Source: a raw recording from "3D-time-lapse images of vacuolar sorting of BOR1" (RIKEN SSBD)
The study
The authors ask whether the adaptor complexes AP-3 and AP-4 take part in intracellular trafficking of BOR1, a plasma-membrane borate exporter of Arabidopsis roots, after boron supply is raised. They image wild-type controls and ap3 and ap4 subunit mutants.

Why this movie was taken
It is the ap3m-1 series (no AP-3 mu subunit) in a set comparing genotypes under the same shift. A living 4-day-old seedling, grown on 0.5 µM boric acid, was moved to 100 µM at time 0, before the first frame. Left: root epidermis with BOR1-GFP in grey, expressed from the BOR1 promoter with its 5'UTR, which mediates boron-dependent translational control, so synthesis as well as trafficking may affect signal. Right: same field, GFP green, membrane and endocytosis dye magenta (FM4-64, inferred from a companion series; staining time unknown). Single confocal plane, 23 °C; each panel 160 µm wide. Nine frames: nominally 3, 15, 30, 45, 60, 75, 90, 105 and 120 min. Frames 6 and 8 (75, 105 min) are black placeholders. Each is a separately refocused, unaligned snapshot; position, tilt and focus can jump, and single puncta cannot be followed. Laser and gain were constant; contrast is fixed per channel, without bleach correction. Brightness is not comparable between movies.

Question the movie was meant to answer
Without AP-3 mu, do the amount and location of BOR1-GFP in root epidermal cells change over 2 h of high boron, and if so how and when?

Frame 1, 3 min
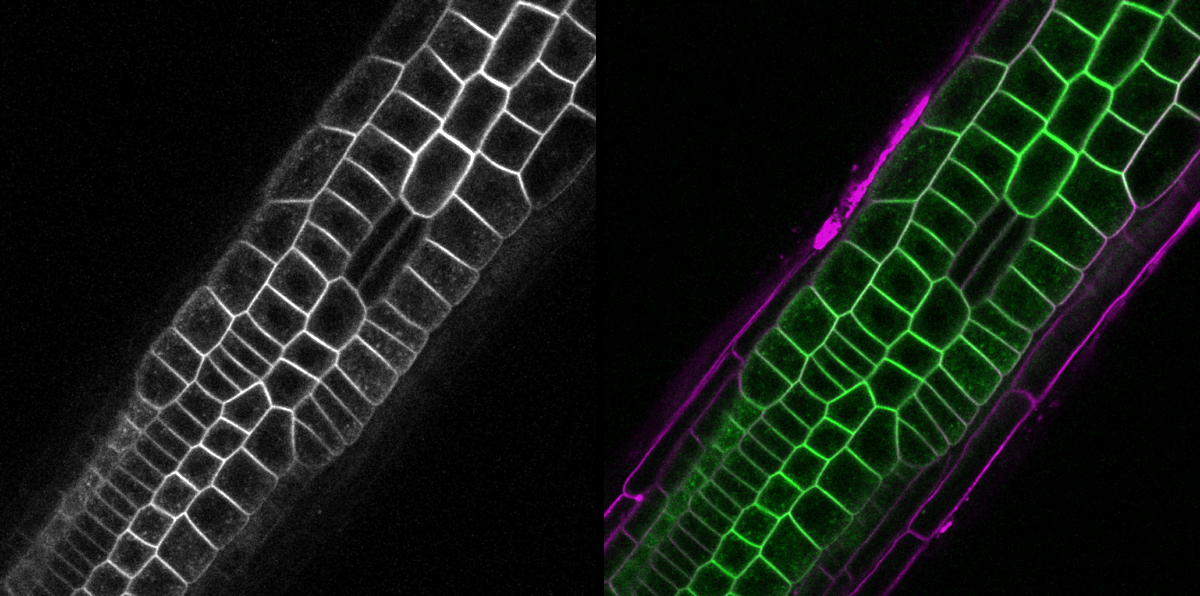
BOR1 exports borate from root cells, moving scarce boron inward toward the vascular tissue. When boron is plentiful the plant removes it: in wild-type roots, other work shows that BOR1 is ubiquitinated, endocytosed and carried through the trans-Golgi network/early endosome and multivesicular bodies to the vacuole for degradation, while its 5'UTR lowers new synthesis. AP-3 normally sorts certain cargoes to the vacuole or its membrane, so this mutant tests whether BOR1 clearance needs that route.

Three minutes into high boron, the epidermis still looks boron-starved. Files of short, probably meristematic cells hold most BOR1-GFP in their plasma membranes, drawn as sharp continuous outlines, so reaching the surface does not require AP-3 mu. Along the root flanks, the outward faces carry less BOR1-GFP than the cross-membranes between neighbours, consistent with the known inward polarity, although this plane shows little of the inner face. The overlying root cap cells take up dye but show almost no BOR1-GFP, and one pair of narrow epidermal cells is also nearly unlabelled, so expression varies by cell.

Inside the cells, BOR1-GFP is a weak haze with small faint puncta, probably Golgi or endosomal pools from ongoing secretion and recycling. One time point cannot tell these from early boron-induced uptake.

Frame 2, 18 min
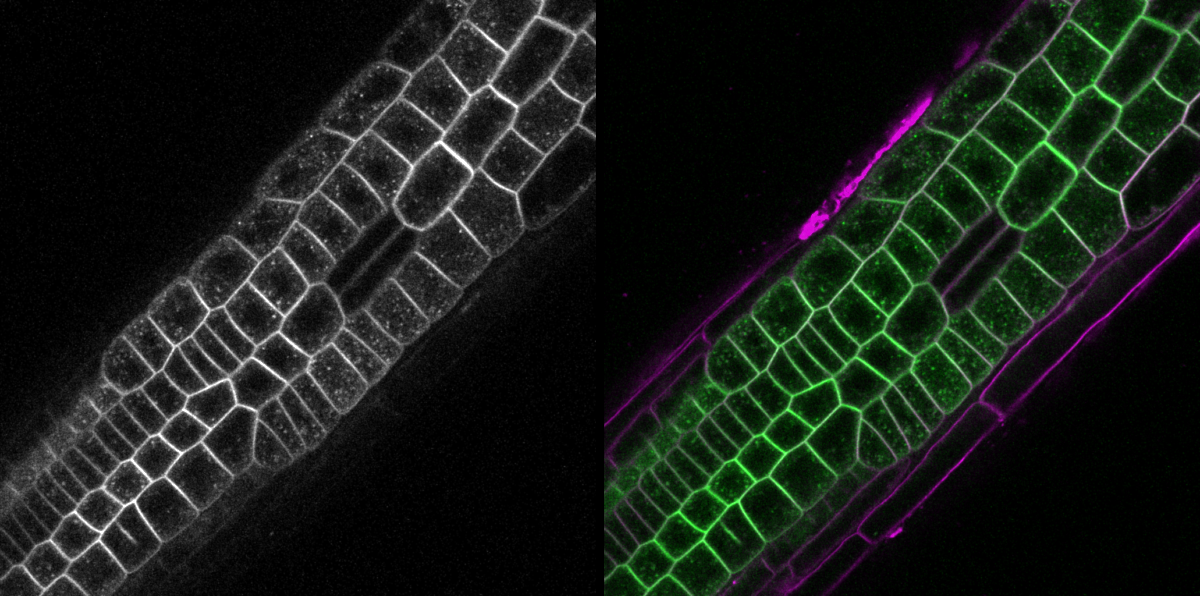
Cells are now holding more BOR1 in internal compartments, as expected if high boron has begun to drive endocytosis without AP-3 mu. By this second snapshot (nominally 15 min), BOR1-GFP puncta are about twice as dense in the cytoplasm as at 3 min. Refocusing could alter the count, but membranes are sharp at both times and wild-type roots gain puncta over the same interval, so focus alone is an unlikely explanation.

Roughly half of these puncta also carry FM4-64, far more than chance alignment gives. That fits trans-Golgi network/early endosomes, where endocytosed dye and recycling or secreted cargo meet, so some newly made BOR1 may be included.

Most BOR1 still outlines the plasma membrane, which has dimmed by only about a tenth, and no large vacuolar lumen has filled with GFP. Uptake seems to have started, while delivery to the vacuole is still untested.

Near the tip, one cell is dividing: a cell plate about 8 µm long now spans part of its width, carrying both FM4-64 and BOR1-GFP. Vesicle traffic is therefore delivering BOR1 to a new membrane even as removal begins.

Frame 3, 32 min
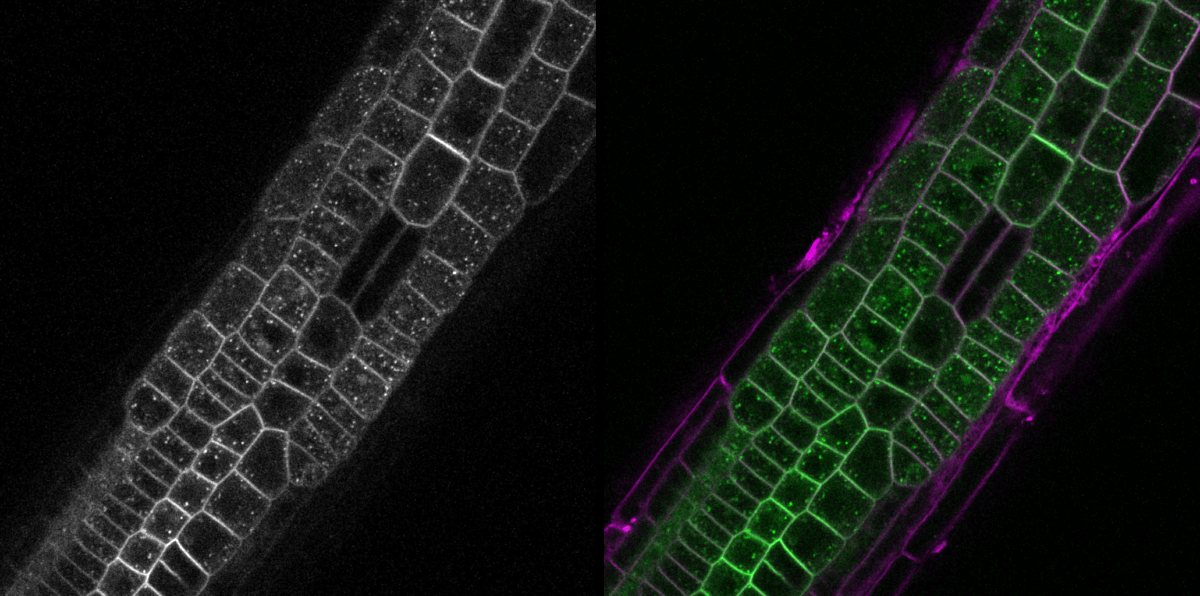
BOR1 is now moving from the cell surface into internal compartments, so this early step of clearance proceeds without AP-3 mu. Between the nominal 15 and 30 min snapshots, BOR1-GFP in the plasma membrane falls by more than a third, while puncta stay as dense and the brightest class becomes nearly twice as common. Bleaching or reduced synthesis could help dim the membranes, but neither readily explains brighter puncta. Wild-type roots show the same exchange at this time, which strengthens the case for endocytosis over stalled secretion, though it does not trace individual molecules.

Fewer puncta now carry FM4-64, about a third rather than half. BOR1 is probably passing from early endosomes into later ones such as multivesicular bodies, which the dye reaches more slowly. Response varies: several large cells have few puncta, and one cross-membrane stays very bright.

A few cells also show diffuse patches beside dark, nucleus- or vacuole-like regions. These could be early vacuolar GFP, or merely cytoplasm and out-of-focus compartments, so delivery to the vacuole remains unproven.

In the dividing cell the plate has reached one side wall and extends about 10 µm toward the other, still labelled with BOR1-GFP.

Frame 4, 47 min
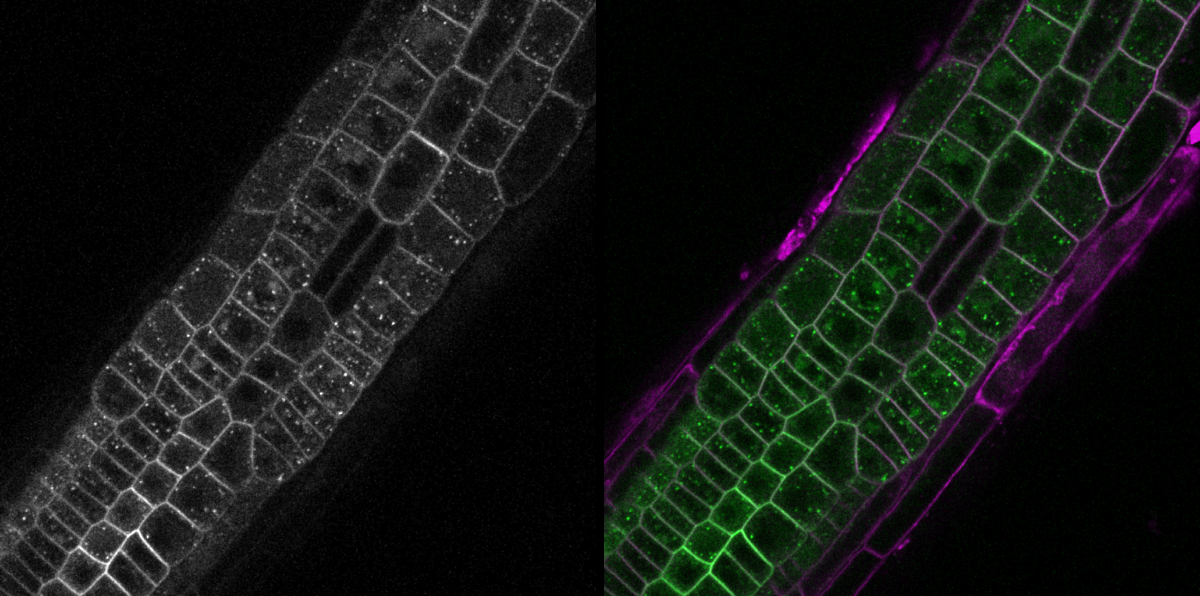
BOR1 clearance continues without AP-3 mu, but with no new surge of uptake: plasma-membrane BOR1-GFP falls by about a seventh between the nominal 30 and 45 min snapshots, while puncta become slightly fewer. That would fit BOR1 leaving endosomes at least as fast as it enters, though refocusing can change counts and bleaching or reduced synthesis may add to the dimming. Only about a quarter of puncta now carry FM4-64, as expected if cargo sits mainly in late endosomes.

Diffuse patches persist, and several cells now hold rounded or irregular BOR1-GFP bodies a few micrometres wide, larger than the puncta around them. Wild-type cells at this time show puncta but no such bodies. They are probably small vacuoles keeping fluorescent GFP, or endosome clusters; without a vacuole marker this remains unproven.

Loss is uneven. The brightest membranes near the tip include those of the dividing cell, whose new cross-wall now spans it. Its two daughters have almost no puncta, so they may be removing BOR1 more slowly than their neighbours.

A lateral root cap cell against the epidermis is now flooded with FM4-64, having looked ragged at 30 min; it has probably lost membrane integrity, as dying cap cells do.

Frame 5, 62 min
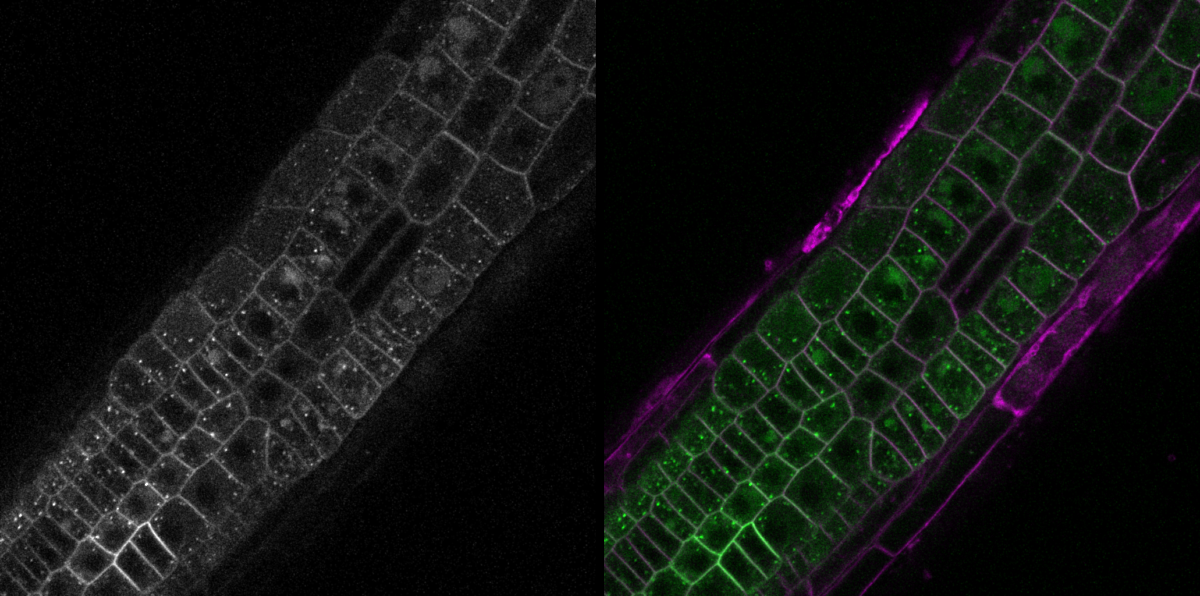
Without AP-3 mu, BOR1-GFP now appears to be lingering in vacuoles, and this is where the mutant departs from wild type. Between the nominal 45 and 60 min snapshots, more epidermal cells develop diffuse, rounded or lobed BOR1-GFP regions, several to about 10 µm across, often beside a dark nucleus-like area and flanked by puncta. They are too broad for single endosomes and recur in several files, which favours vacuolar lumens. Wild-type cells at the same time show puncta and a dark nucleus but no such regions. Without a vacuole marker, perinuclear cytoplasm remains possible in some cells.

Arabidopsis AP-3 mutants are known to have misshapen vacuoles and defective vacuolar protein degradation (PMC8905187). BOR1-GFP probably arrives but is destroyed or quenched too slowly to stay invisible.

The plasma membrane keeps losing BOR1, down to about a third of its 3 min level, much as in wild type, while FM4-64 still draws the outlines sharply. Uptake is therefore not obviously delayed.

Several older cells have fewer or fainter puncta, as if cargo is passing onward, whereas young cells toward the tip keep bright puncta. The daughters of the recent division keep vivid end walls and dark, nearly punctum-free interiors.

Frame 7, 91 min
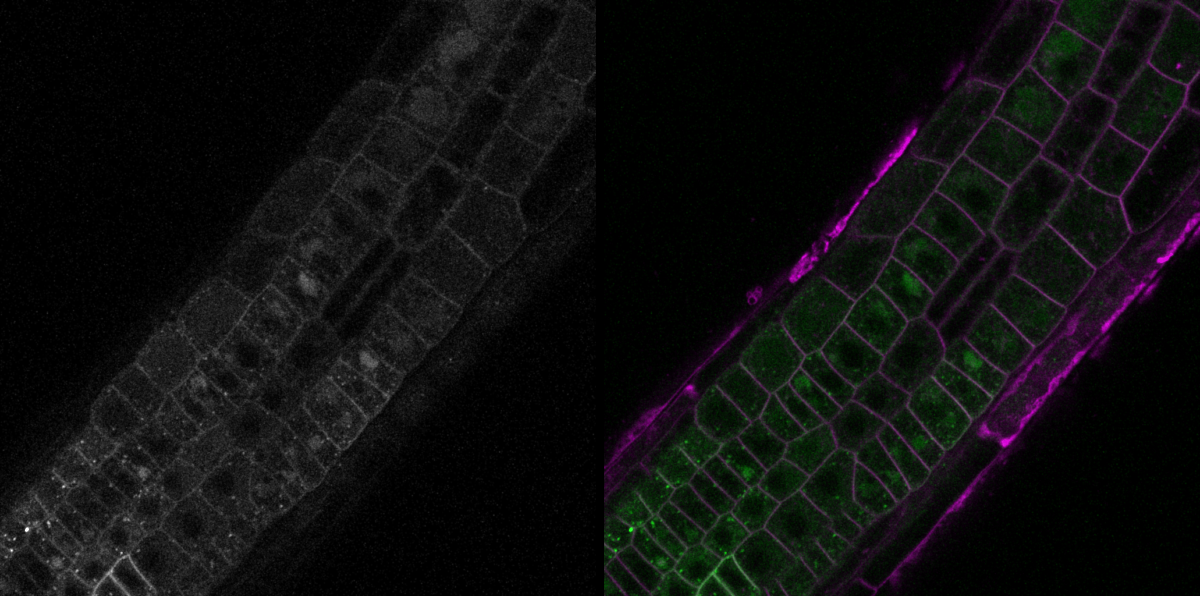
Without AP-3 mu, root cells are emptying the endosomal pool as well as the surface, yet GFP persists in probable vacuoles. Between the nominal 60 and 90 min snapshots, BOR1-GFP puncta fall by more than half and become faint in the older epidermal cells, and membrane signal halves, leaving most outlines drawn mainly by FM4-64. Broad vacuole-like patches still stand out in several cells that have lost most of their bright puncta. Bleaching or a shifted plane could dim everything, but would not readily spare these patches.

Wild-type roots lose surface and punctate BOR1-GFP to the same extent by this time, but show no comparable patches. Upstream steps therefore run on time, and the difference lies at the vacuole: its proteases or acidity probably act slowly on GFP without AP-3 mu. The patches do dim by about a quarter, so breakdown is weakened rather than absent.

Young cells toward the tip still keep bright puncta, as they do in wild type. The most strongly labelled cross-membranes belong to the recently divided cell, although these too are dimmer. The skipped 75 min snapshot leaves the timing of the puncta loss unresolved.

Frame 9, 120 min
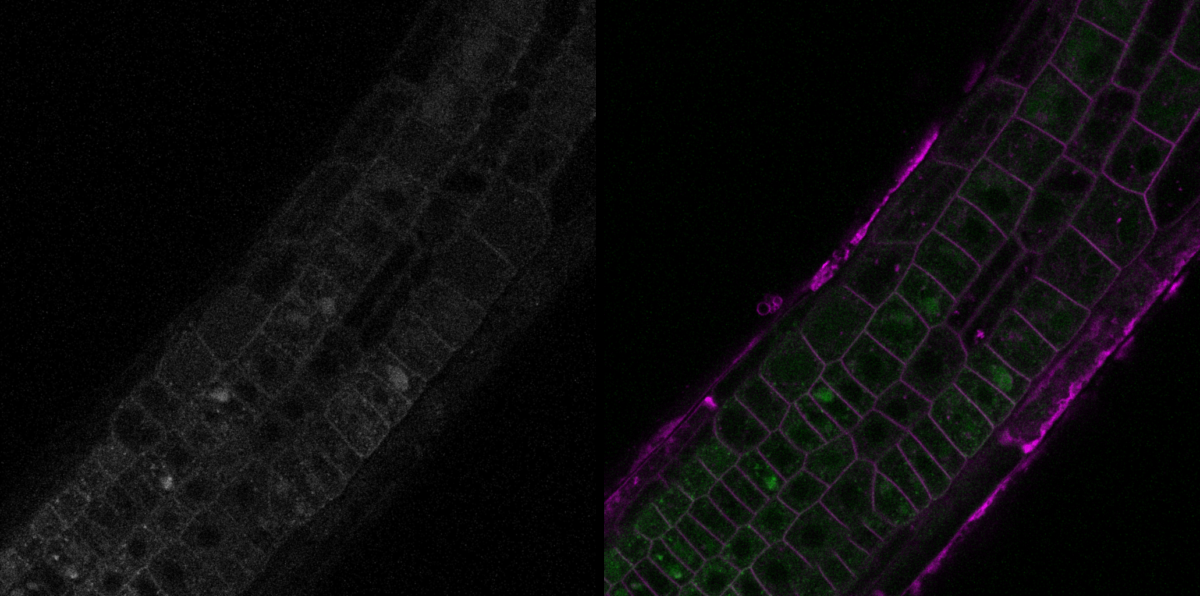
Without AP-3 mu, the root has cleared nearly all surface and endosomal BOR1-GFP by two hours, while a residue stays in probable vacuoles. Between the nominal 90 and 120 min snapshots, puncta fade even in the young cells toward the tip, and membrane signal falls to about a tenth of its 3 min level, as in wild type. The end wall of the recently divided cell, still just inside the field, has lost more than half its signal, so these late-holding membranes clear too.

The broad vacuole-like patches dim in older cells; slow breakdown, bleaching or tilt may contribute. Compact bodies several micrometres across still stand out in some younger cells, probably small vacuoles retaining GFP. In wild type at this time the cell interiors hold no such bodies and almost no puncta, and overall interior signal keeps about a fifth of its starting value rather than a third.

FM4-64 spots are about as common as at 90 min, and few now carry BOR1-GFP, so the endocytic compartments the dye reaches hold little BOR1.

AP-3 mu therefore seems unnecessary for BOR1 uptake and its timing, but probably helps the vacuole finish destroying BOR1-GFP.

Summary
BOR1 exports borate from root cells toward the vascular tissue. In wild type, other work shows that high boron sends it from the plasma membrane through endosomes to the vacuole for degradation (PMC8136889), while its 5'UTR lowers synthesis.

In this ap3m-1 root, BOR1-GFP begins mainly in the plasma membrane (3 min). Puncta double by nominal 15 min, about half carrying FM4-64 as early endosomes would, and the brightest become commoner by 30 min as outlines dim and dye overlap falls, which is best explained by endocytosis and passage to late endosomes. At 45 min membranes dim further while puncta thin slightly. Broad patches, probably vacuoles holding GFP, become common by 60 min. By 90 min older cells have lost most surface and punctate signal but keep these patches, whereas young cells toward the tip keep bright puncta. By 120 min membranes hold about a tenth of their initial signal and some compact bodies remain. Bleaching and reduced synthesis may contribute to the overall loss.

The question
Yes: without AP-3 mu, BOR1-GFP changes in both amount and location. It moves from membrane to puncta (3 to 30 min), then to probable vacuoles (from 45 min, clearest at 60 and 90 min), and total signal falls strongly by 120 min.

Two wild-type roots lose membrane BOR1-GFP on the same schedule (about a third left at 60 min, a tenth at 120 min) and gain and lose puncta similarly, so uptake and endosomal passage show no delay. They do not show the broad patches. The likely mutant effect is therefore late: GFP reaches vacuoles but is broken down or quenched too slowly, consistent with the known vacuolar defects of AP-3 mutants (PMC8905187). One mutant root, no vacuole marker and light history limit this, since GFP also persists in wild-type vacuoles in the dark (PMC8136889). The blank 75 and 105 min frames limit timing.

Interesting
1. Two adjacent narrow cells lack BOR1-GFP from 3 min onward, although FM4-64 outlines them. They may be sisters from a longitudinal division that inherited a silenced transgene, or cells of different identity. The absence is fairly certain, the cause a guess. Test with lineage imaging, an independent promoter reporter and BOR1 immunostaining.

2. Several large cells in the same central file begin with strong membranes and dark interiors, then lose surface BOR1 while showing few puncta (30 and 45 min). They may pass cargo through endosomes faster, or a large vacuole may fill this plane. Confidence is moderate for the pattern, low for the cause. Test with z-stacks, hair/non-hair fate markers and endosome markers.

3. One cell near the tip builds a cell plate labelled with BOR1-GFP and FM4-64 (15 and 30 min, spanning the cell by 45 min). Its daughters then keep vivid end walls and few puncta through 90 min, dimming by 120 min. Division may delay BOR1 removal, or traffic to the plate may resupply it. The division is certain, the link a guess from one cell. Test with a cell-cycle marker and photoconvertible BOR1.

